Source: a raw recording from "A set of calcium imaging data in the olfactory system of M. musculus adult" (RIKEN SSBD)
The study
In vivo two-photon GCaMP imaging at several levels of the adult mouse olfactory system (sensory neurons, their axon terminals, mitral/tufted cells). The collection compares activity during nasal airflow (natural breathing, artificial sniffing or continuous flow) and during odors at several dilutions.

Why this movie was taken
It is one recording of that series, with benzaldehyde 1:10000 under continuous nasal airflow; a matching recording used periodic artificial sniffs. Odor, dilution and airflow are inferred from file labels; the odor itself may be pulsed. The cells are mitral/tufted cells, inferred to be dendrites in glomeruli; GCaMP variant not recorded. Both panels show the same 509 x 24 µm strip, 0.66 µm per pixel. Top: GCaMP fluorescence (gray, brighter when calcium rises). Bottom: dF/F against the mean of 41-46 s, 4 µm blur: black no change, red +30%, yellow +80%, white +150% or more, blue -25%, cyan -50%. There are 188 frames, 0.106 s apart, each the mean of 3 scans, covering 41.0-60.8 s of a 315 s recording. Stimulus times were not recorded; the first of six odor presentations is inferred to start at about 48 s. There is no breathing trace and no motion, bleaching or detector-offset correction.

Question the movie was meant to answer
Does fluorescence along the strip change around the inferred odor onset under continuous airflow, and if so where, when and in which direction?

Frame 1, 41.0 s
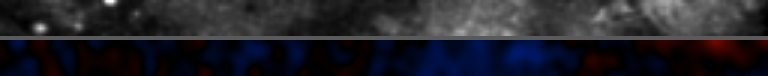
The strip probably crosses several glomeruli of the olfactory bulb, where each mitral or tufted cell spreads an apical dendritic tuft. In the mouse, sensory neurons expressing the same odorant receptor converge on a glomerulus and release glutamate onto these tufts. Synaptic depolarization and back-propagating spikes bring in calcium, which GCaMP reports, while periglomerular and short-axon cells supply inhibition that can hold a tuft silent or push it below rest. Sensory neurons also respond to airflow pressure, so breathing normally imposes a rhythm on this circuit. Continuous flow should weaken that rhythm, letting the experiment ask which tufts benzaldehyde excites or suppresses without periodic sniff drive.

The tissue is now in its pre-odor state, about 7 s before the inferred onset. Broad patches of textured neuropil, likely tufts, are separated by dimmer gaps, and a few compact bright spots near one end could be small cell bodies or dendrites cut in cross-section. Calcium in the large central patch sits modestly below its own baseline mean, while the patch near the opposite end from the spots sits slightly above. Because this frame belongs to the baseline window, these offsets probably reflect spontaneous or airflow-driven activity, though slight tissue movement could contribute.

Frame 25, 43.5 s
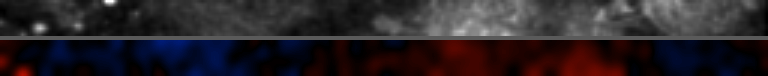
The tufts remain in their resting, pre-odor state, with calcium wavering around its mean and no lasting rise or fall. The large central patch swings from about 6% below baseline to 10% above within 0.2 s, dips again near 42.3 s, and is about 5-8% up now together with the neuropil beside it. These reversals are small and no patch holds its sign, so the present rise is not a response.

The glomeruli are not following one shared rhythm. The patch at the end away from the compact spots sometimes opposes the central patch, as at 41.0 and 42.3 s, but joins it near 43.2 s, so over the interval the two are nearly independent. In the matching recording with imposed sniffs the same patches rise and fall together every 0.6 s, so continuous flow has largely removed that common drive. What is left is probably separate spontaneous input to each glomerulus. Movement within the image plane is only a fraction of a micrometre and explains little of the central swings, though axial movement cannot be excluded. These swings set the level an odor response must exceed.

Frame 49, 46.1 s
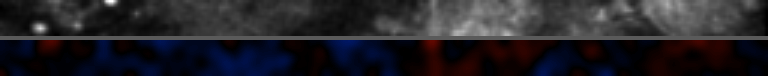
The tufts are still in their pre-odor state, but one glomerulus-like patch now shows its own brief activity. The dim neuropil between the compact spots and the large central patch averages about 10-13% above its mean near 44.8 s and again near 45.7 s, reaching 15-18% in places, and falls back to or slightly below baseline within about 0.4 s each time. With the detector offset left in, the true change is probably larger. Its tufts probably receive short bursts of shared input, from spontaneous or airflow-driven sensory neurons or from local external tufted cells, which burst spontaneously in mouse bulb slices (PMC5776129). The matching sniff recording shows this indicator following a 0.6 s cycle, so such brief events are within its reach. Axial tissue movement remains possible, though at 45.7 s the other patches stay near or below baseline.

Two clear rises do not establish a breathing rhythm. The central and far-end patches keep no fixed relation: both are low at 44.0 s and slightly raised now. With most tufts back near their means, any odor response must outlast or exceed these transients.

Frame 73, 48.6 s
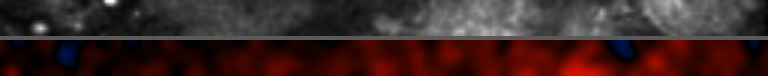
The tufts appear to leave their resting state at the end of this interval, probably because benzaldehyde has reached the sensory neurons and their glutamate release is depolarizing several glomeruli at once. Until 48.5 s each patch still wavers around its mean, the largest departures being a far-end dip of about 10% at 47.1-47.6 s and similar central lows. Then by 48.6 s calcium is up along most of the strip, by about 5-10%, and most strongly in the neuropil between the large central patch and the far-end patch, which averages about 16% and reaches 28%. The rise is weaker toward the compact spots, where little changes. A small area beside the far-end patch stays below baseline, but it has been about 5-9% low since 47.4 s, so that deficit is not caused by the odor.

The timing fits the inferred onset near 48 s, and the breadth sets this apart from earlier single-patch transients. It is still one time point, no larger than the strongest of those transients, so a brief airflow- or movement-driven brightening remains possible until it persists.

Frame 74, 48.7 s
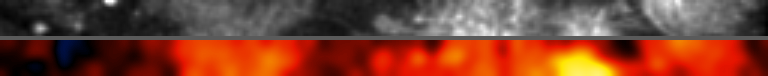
Several glomeruli are now strongly excited together, supporting the odor response suspected at 48.6 s. Within about 0.1 s, calcium rises to roughly 40-50% above baseline in the dim patch near the compact spots, much of the large central patch and the far-end patch. The neuropil between the central and far-end patches, already ahead at 48.6 s, reaches about 80% or slightly more. Sensory axons are probably releasing glutamate onto all these tufts, with spikes adding calcium; the leading glomerulus may receive stronger or earlier input.

The increase follows tissue boundaries: the gap before the central patch rises only slightly, and the compact-spot end stays near or below baseline. That pattern, with the texture largely in place and amplitudes above the earlier transients, makes movement a weaker explanation. An airflow change at odor switching could still contribute. The small low area beside the far-end patch has returned to about baseline, so it gives no evidence of sustained suppression.

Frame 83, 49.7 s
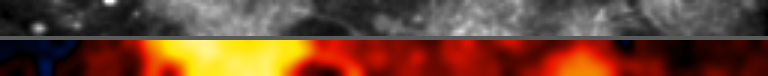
The odor response is now splitting into glomeruli with different time courses, carried by two surges about 0.5-0.6 s apart. The dim patch near the compact spots averages about 65-75% above baseline from 48.8 to 49.2 s, climbs to nearly 100% at 49.5-49.6 s, and is still about 85% at 49.7 s, so its tufts are probably receiving continuing or growing input. The leading neuropil beside the far-end patch instead averages about 120% at 48.8-49.0 s, reaching 150% or more at its core, holds near 50% through the second surge and is at about 40% now. Glutamate input itself can adapt, facilitate or persist differently between glomeruli (PMC8059884); receptor adaptation, synaptic depression or local inhibition could also shorten a response.

The central and far-end patches peak at 48.8 s, fall to about 30% and 13% by 49.1-49.2 s, recover at 49.4-49.5 s, and drop again by 49.7 s, when the far-end patch is only slightly raised. In the matching recording, imposed sniffs produce two similar peaks, and falls of about 40% within 0.3 s, so the indicator can follow these drops. Residual airflow modulation or uneven odor arrival could pace the surges here; axial movement cannot be excluded. The neuropil at the compact-spot end nearest the dim patch rises only about 10-15%, perhaps partly spill-over from its active neighbour, and the farthest part barely changes.

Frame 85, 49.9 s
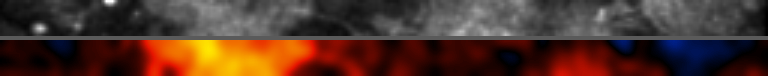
Excitation is ebbing across the responding glomeruli together, while the far-end patch has already returned to about its resting level. The dim patch near the compact spots, which had the longest response, falls from about 85% to 65% and then 53%. The leading neuropil slips from about 42% to 17%, and the central patch nearly reaches baseline at 5%. A shared decline suggests that sensory drive has dipped or bulb-wide inhibition has risen; whether the odor is still present is unknown.

The far-end tufts average only about 2-3% below baseline at 49.8 and 49.9 s, with patches near 9% below. That is within their pre-odor wavering, so it marks the end of their excitation rather than suppression. The dim patch's fall shows that its input was not steady either.

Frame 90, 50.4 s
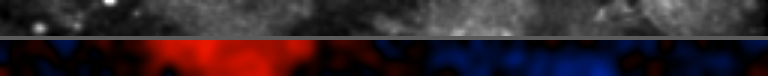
The glomeruli are now ending their excitation in different ways: one is still clearing calcium while its neighbours settle at or slightly below rest. In the dim patch near the compact spots, calcium falls from about 53% to 20% above baseline within 0.5 s, with a brief hold near 40-45% at 50.0-50.2 s; overall the decay is roughly exponential with a time constant near 0.5 s. Sensory drive there has probably weakened or stopped, leaving calcium extrusion and GCaMP unbinding to set much of the decay.

The central patch averages about 3-5% below its mean from 50.1 s onward. The leading neuropil beside the far-end patch, earlier the strongest responder, drops from about +17% to 8% below baseline. This undershoot could reflect reduced sensory input, inhibition from periglomerular or granule cells, or reduced spiking after strong excitation. In other mouse recordings, suppressed mitral/tufted calcium was nearly always accompanied by less glutamate input (PMC8059884). The far-end patch stays about 2-3% low without a rebound. A uniform loss of signal cannot explain the differences in time course, but these deficits are shallow, and local focal drift remains possible.

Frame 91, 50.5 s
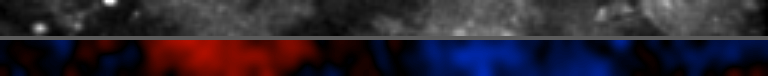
The central tufts move further below rest while the dim patch near the compact spots is still clearing its calcium. The central patch deepens from about 4-5% to 10-11% below its pre-odor mean, joining the 8% deficit already present in the neighbouring neuropil that led the response. The central patch has been slightly low since about 50.1 s, so this could be a developing undershoot, but most of the depth arrives in a single step. Reduced sensory drive, periglomerular or granule-cell inhibition, or a pause in tonic firing after the excitatory burst could lower calcium in both.

The dim patch slips from about 20% to 14% above baseline, while the leading neuropil and the far-end patch hardly change and the compact-spot end stays at rest. The step is therefore not shared by every responding patch, which argues against one bulb-wide drop in drive, although a small local focal shift could contribute. The added central depth must persist before it counts as suppression.

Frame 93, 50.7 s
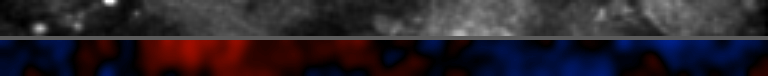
The central tufts recover most of their added deficit within about 0.2 s, so the deepening at 50.5 s does not pass the persistence test I set. Their calcium climbs from 10-11% below the pre-odor mean to about 3% below, and the side facing the dim patch returns to baseline. The neighbouring neuropil that led the response stays roughly 6-8% low, having now been below rest for several frames, which keeps reduced input, mild post-excitatory inhibition or a pause in tonic firing plausible there. The far-end patch dips to about 7% below at 50.6 s and only partly recovers, lagging the central patch, so one shared drop in sensory drive does not explain both, although changes this small overlap its ordinary wavering.

The dim patch keeps decaying, to about 11% above baseline in the half nearest the compact spots and 7% in the half toward the central patch. The two halves have moved closely together until now, so this small difference fits one glomerulus with patchy calcium clearance better than two with separate input.

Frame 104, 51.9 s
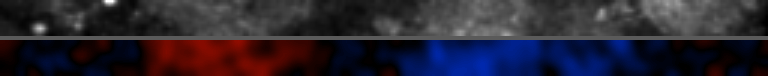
The dim patch near the compact spots has stopped simply clearing calcium and is being re-excited in short bouts. Its tufts rise to about 15% above baseline by 51.2 s, fall to about 6% by 51.4-51.5 s, reach 18% at 51.7 s and slip to about 11% now. These bouts resemble its pre-odor transients in size, so they could be returning spontaneous or airflow-driven bursts on a residual odor response. Both halves of the patch take part, as expected if its tufts share one glomerular input.

The central tufts reach about 12% below rest at 51.3 s, touch baseline near 51.5 s, then drop to about 13% below. Dips and recoveries thus alternate within fractions of a second around a mean about 6% low. The leading neuropil stays roughly 5-9% low throughout, a more continuous deficit, while the far-end patch recovers to about baseline. The central patch is near baseline as the dim patch peaks at 51.7 s and falls as the dim patch subsides, so reciprocal lateral inhibition gets no consistent support; mapping in mouse bulb found strong lateral inhibition scarce (PMC6367436).

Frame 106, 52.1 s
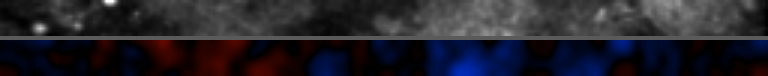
The dim patch near the compact spots ends its latest bout of excitation while the central tufts regain part of their lost calcium, so both move back toward rest. The dim patch's tufts average about 10% above baseline at 52.0 s, then drop within one frame to a patchy 4%, with parts at rest. Their burst input has probably lapsed again.

The central deficit eases over the same 0.2 s from about 13% to 7%, most on the side toward the neighbouring neuropil. The central recovery there begins before the dim patch drops, so release from lateral inhibition by that patch is not needed to explain it; separate input or local focal movement would fit as well. The formerly leading neuropil remains about 5% low but is now broken by spots at rest, which slightly weakens the case for uniform, lasting suppression there. The far-end patch stays near baseline.

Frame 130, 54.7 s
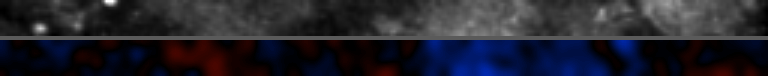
The tufts have left the coordinated odor response and are fluctuating separately, with the central patch fluctuating around a lowered mean. Its calcium dips to 11-13% below the pre-odor level at 52.4, 53.0 and 53.6 s, returns to or above baseline at 52.7 and 53.4 s, and is about 8-10% low again now, averaging roughly 6% low across the interval. Brief returns to baseline therefore do not mean the deficit has gone: pre-odor swings of similar size centred on zero, and these do not. Slightly weaker tonic input or firing could lower the mean while faster events ride on it, but slow local focal drift could do the same. The formerly leading neuropil returns to about baseline between 52.2 and 53.9 s before dropping roughly 7%, so my case for lasting suppression there no longer holds.

The dim patch averages about 5% above rest at 52.5 s and 4% below at 53.0 s, so the residual odor calcium has probably cleared, and its later rise to 9% is probably new, weak input. It is low together with the central patch at 53.0 s, which further weakens reciprocal inhibition. The far-end tufts reach about 9% at 52.6 s, then sit about 4-8% low until 53.9 s, within the range of pre-odor activity.

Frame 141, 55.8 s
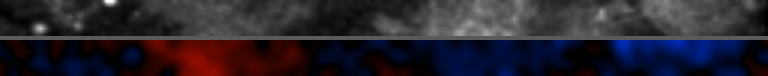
The tufts remain in spontaneous or airflow-driven activity, and the dim patch near the compact spots ends the interval in a new burst of its own. Its calcium wavers around a weak rise, dips about 6% below rest in the half toward the central patch at 55.4 s, then reaches about 12% in the half nearer the compact spots and 6% in the other by 55.8 s. That is comparable to its pre-odor transients, so its tufts have probably regained their intermittent shared input. It needs no new odor pulse, since the other patches do not rise with it.

The central tufts go from about 8-10% below baseline to 5% above at 54.9 s, then fall to 8-13% below by 55.2 s and are about 5% low now. These fast events still ride on a mean about 5% below the pre-odor level, so a shallow lasting reduction remains possible. The far-end patch reverses sign several times, between about 6% above and 7% below, and ends low. Those changes are no larger than its pre-odor wavering and need no separate event.

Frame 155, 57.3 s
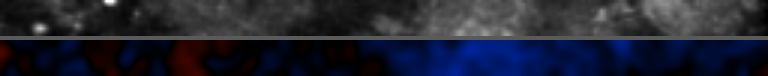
The tufts remain in ongoing low-level activity, and the dim patch's burst proves brief. Its calcium falls from about 12% above rest, on the side nearer the compact spots, to about 4% by 56.1 s, then to about 4-5% below rest at 56.6 s before a faint, patchy return. Shared input to these tufts probably lapsed, and no sustained second response follows.

The central tufts drift from mildly low to about 8% above baseline at 56.5 s, then drop to roughly 11% below by 57.3 s, with a smaller fall in the neighbouring neuropil. The drop from baseline is another fast event, perhaps reduced input, tonic firing or inhibition, while the patch as a whole still averages several percent below its pre-odor level.

The far-end patch reverses from about +4% at 56.4 s to −8% at 56.6 s, while its border with that neuropil stays about 5-10% low throughout. Because this sharp-edged deficit was already present before the odor response, from about 47.4 s, it probably reflects slight tissue displacement rather than suppressed dendrites.

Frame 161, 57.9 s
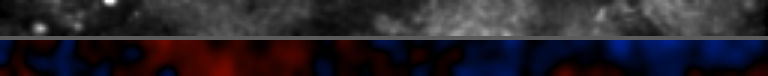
The central tufts fall to their deepest calcium level in the movie so far, then largely recover, while the dim patch near the compact spots begins another weak rise. Central calcium goes from about 5% below its pre-odor mean at 57.4 s to roughly 17-18% below by 57.7 s, and is back to about 3% below now. A brief pause in tonic or airflow-driven firing, from a lapse in input or inhibition by periglomerular or granule cells, could cause this, with renewed spiking restoring calcium. The brightest grains and the dimmer neuropil between them fade in nearly the same proportion and the texture stays in place, which favours a change across the whole tuft over displacement of a few bright structures, though axial movement is not excluded.

The dim patch's tufts climb to about 7% above baseline from 57.7 to 57.9 s, as the central tufts recover. That shared rise again argues against simple reciprocal inhibition, and it is weak even for the spontaneous bursts seen earlier. The far-end patch goes from about +4% at 57.5 s to 5% low now, so there is no coordinated second odor response.

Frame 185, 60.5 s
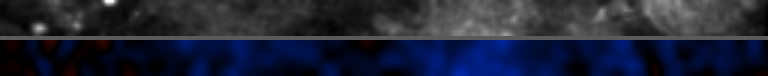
The tufts finish the interval in a shallow shared low, with no second odor response. The dim patch's weak burst is over by 58.4 s, and its calcium then stays mostly about 2-7% below rest, its longest quiet spell so far. Its tufts have probably lost their intermittent shared input for now.

The central and far-end tufts rise together by roughly 7-8% at 58.4 s, and both are low by 58.8 s. At 59.1 s the central patch rises while the far-end patch is slightly low, and at 59.6 s the far-end patch rises alone, so they do not simply share one drive. By 60.1 s both are down, and by 60.5 s the deficit spans most of the strip, about 10% in the central tufts and 4-6% elsewhere.

Weaker airflow-driven sensory input or broader inhibition could lower tonic firing across glomeruli. Bleaching or slow focal drift could also contribute to so broad and shallow a loss, although the compact-spot end remains at rest. The brief excitation after 48.6 s therefore remains the only convincing odor-linked excitation. The central tufts have averaged about 5% below their pre-odor level since it ended, too little to establish suppression here.

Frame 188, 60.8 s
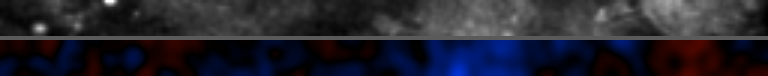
The shared low breaks up within 0.3 s as the glomeruli return to separate, weak fluctuations. The dim patch's tufts go from about 5% below rest to roughly 2-4% above by 60.6-60.7 s, then slip back to about baseline, with a faint rise only on the side nearer the compact spots. The far-end tufts recover later, from about 4% low to 5% above by 60.8 s. The central tufts stay about 8-10% below their pre-odor mean throughout.

Bleaching, which I offered for the 60.5 s low, cannot explain a loss that reverses this quickly; a brief dip in airflow-driven input or a small focal shift fits better. The central deficit could reflect reduced tonic input, firing or local inhibition. Single dips there have repeatedly reversed, but they ride on a mean about 5% below the pre-odor level, which local focal drift could also produce. As the movie ends, the multi-glomerular excitation beginning near 48.6 s is still the only convincing odor-linked change.

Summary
Sensory neurons sharing an odorant receptor converge on a glomerulus and excite mitral/tufted dendrites with glutamate. GCaMP reports the resulting calcium, while periglomerular, short-axon and granule cells supply inhibition. From 41.0 to 48.5 s, the glomerulus-like patches wavered independently around rest, and the dim patch near the compact spots rose 10-13% near 44.8 and 45.7 s. Calcium then increased along most of the strip at 48.6 s and strongly in several patches by 48.7 s, probably because benzaldehyde had reached the sensory neurons. The response came in two surges about 0.5-0.6 s apart. The neuropil between the central and far-end patches averaged about 120% at 48.8-49.0 s (150% or more at its core) and fell to about 40% by 49.7 s, while the dim patch rose from 65-75% to nearly 100% at 49.5-49.6 s. The central and far-end patches peaked at 48.8 s and again at 49.4-49.5 s, dipping between. Excitation ebbed from 49.7 s, and the dim patch fell to 14-20% by 50.4-50.5 s with a time constant near 0.5 s. Weak, separate fluctuations then continued to 60.8 s, the central patch averaging about 5% below its pre-odor level, with no second coordinated response.

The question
The movie answers this largely. Fluorescence clearly rises around the inferred onset: it begins at 48.6 s, is unmistakable at 48.7 s, and is strongest from 48.8 to 49.7 s. The increase involves the dim, central and far-end patches and especially the neuropil between the last two; at the compact-spot end, neuropil next to the dim patch rises only 10-15%, which may be spill-over. Afterward the central patch dips repeatedly by about 10-18% (deepest at 57.7 s). Single dips reverse, but its mean stays about 5% low, against about 1% low before the odor; slow focal drift could produce this. Attribution to benzaldehyde remains inferred: there is one presentation, no recorded stimulus time and no blank, so an airflow change at switching is possible. The matching sniff recording shows the same patches oscillating together every 0.6 s before the odor, with swings over three times larger in the central patch; under continuous flow that common rhythm is absent. Its odor response begins about 0.2-0.3 s later, with similar peaks except a larger far-end response, so continuous flow removes the sniff rhythm but not the odor excitation. One trial of each cannot separate airflow from trial differences.

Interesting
1. Neighbouring glomeruli may shape the same odor differently: one patch peaks early and fades while the dim patch grows over the two surges. This could reflect different glutamate input, which adapts or facilitates by glomerulus in other mouse work (PMC8059884), or local inhibition. I am moderately confident in the difference, but not its cause. Repeating trials with motion correction and imaging glutamate alongside tuft calcium would test it.

2. The dim patch shows brief bursts of about 10% before the odor (44.8, 45.7 s) and again afterward (such as 55.8 s), often without its neighbours. Its tufts may share external tufted cell bursting or airflow-driven input. Confidence is moderate to low. Stopping airflow, recording respiration and blocking sensory input would separate these sources.

3. The central tufts settle slightly below their pre-odor level, and the sniff recording shows a similar mean deficit of about 7%. This could be reduced tonic input, a pause in firing or inhibition. At the deepest dip the bright grains and surrounding neuropil fade almost equally, and movement within the image plane is small, but axial drift remains possible. Confidence is low to moderate. A calcium-insensitive reference fluorophore, blank trials and local GABA receptor block would test it.

